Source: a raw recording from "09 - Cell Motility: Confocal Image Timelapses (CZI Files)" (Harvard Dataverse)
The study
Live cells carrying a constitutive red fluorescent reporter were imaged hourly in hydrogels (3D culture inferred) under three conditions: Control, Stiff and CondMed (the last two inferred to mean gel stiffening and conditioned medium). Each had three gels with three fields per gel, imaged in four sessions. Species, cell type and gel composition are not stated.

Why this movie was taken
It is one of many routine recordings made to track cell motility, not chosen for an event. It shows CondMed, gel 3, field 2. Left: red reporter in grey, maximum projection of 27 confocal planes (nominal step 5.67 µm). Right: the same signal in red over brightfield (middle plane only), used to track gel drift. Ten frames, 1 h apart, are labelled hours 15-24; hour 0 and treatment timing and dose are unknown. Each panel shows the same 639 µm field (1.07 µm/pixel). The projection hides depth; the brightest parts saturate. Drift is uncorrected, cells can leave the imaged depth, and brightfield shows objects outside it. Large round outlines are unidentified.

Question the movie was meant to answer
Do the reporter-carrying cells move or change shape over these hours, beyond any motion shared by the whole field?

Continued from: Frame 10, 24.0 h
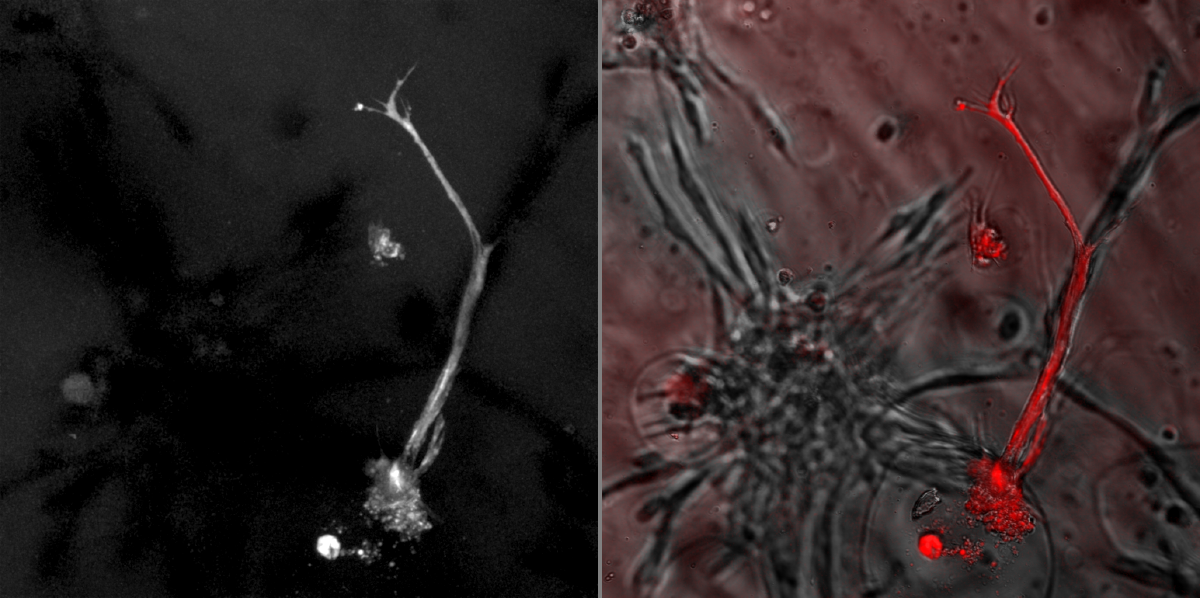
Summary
Reporter-carrying cells explore their gel with protrusions while their bodies stay largely anchored. One polarised strand over 400 µm long dominates the reporter signal; a near-break in reporter at its mid-shaft junction at 22 h suggests several cells joined end to end. From 15 to 17 h reporter fills a sideways prong, which brightfield had already outlined, out to a small rounded body, then holds. The forward prong loses length by 18 h, leaving a spot at its former tip, nearly empties of reporter at 21 h, regrows about 25 µm by 22 h, branches at 23 h and resolves into one main spike at 24 h. Actin assembly and grip probably shift between branches, but neither was imaged. The shaft and base follow the gel's slide of about 23 µm.

A dim pair beside the unlabelled or weakly labelled aggregate closes up by 18 h, separates at 20 h, compacts by 22 h and separates again at 23 h, which suits adhering, contractile cells. The ragged fragment and bright debris mainly follow the gel. One unlabelled strand of the aggregate advances its tip about 90 µm between 17 and 24 h, with a pause at 22 h. Gel marks around it stay sharp and still, so refocusing is unlikely to explain it.

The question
Partly. Reporter-carrying cells change shape beyond shared motion: the strand's sideways prong fills and meets its knob (15 to 17 h) and its forward process rebuilds (21 to 24 h), while shaft, base and debris move together. The dim pair also moves independently, by up to about 12 µm an hour. Its larger body ends roughly 15 µm from its starting place, after reversals, so this is local displacement rather than clear migration. Sustained body travel is not shown for the labelled strand. The clearest sustained movement is in unlabelled cells, which the reporter would not track. Depth tilt in the projection, few labelled cells, hourly sampling and single-plane brightfield limit the answer. Reporter brightness cannot be read as expression: strand and debris dim to about 19 h and brighten afterwards together, and diffuse haze falls and rises likewise in control and stiffened gels. One CondMed field cannot show whether conditioned medium matters.

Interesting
1. The strand's tip keeps one knobbed prong steady while its neighbour repeatedly remodels. A rounded body stood at the knob's site before reporter reached it, so the prong may have gripped something already there, or refilled an older swollen tip. The persistence is sure; the grip is a guess, though fibroblasts in synthetic gels do gather vinculin at protrusion tips [PMC3857815]. Imaging paxillin, F-actin and membrane with matrix beads, then cutting the prong by laser, would test it.

2. The dim pair's repeated approach and separation could reflect alternating contraction between adhering cells. I am fairly sure of the motion, less of its cause, since rotation, two lobes or dying cells remain possible. Nuclear and membrane labels, a death dye, minute-scale z-stacks and myosin inhibition would distinguish these.

3. The aggregate's strand gains about 13 µm an hour while the labelled strand's shaft stays put. Cells at the aggregate's edge may be pushing outward collectively, perhaps along paths softened by proteolysis. I am fairly sure of the advance and unsure of the mechanism. A label in every cell, z-stacks in brightfield and a protease inhibitor would test it.

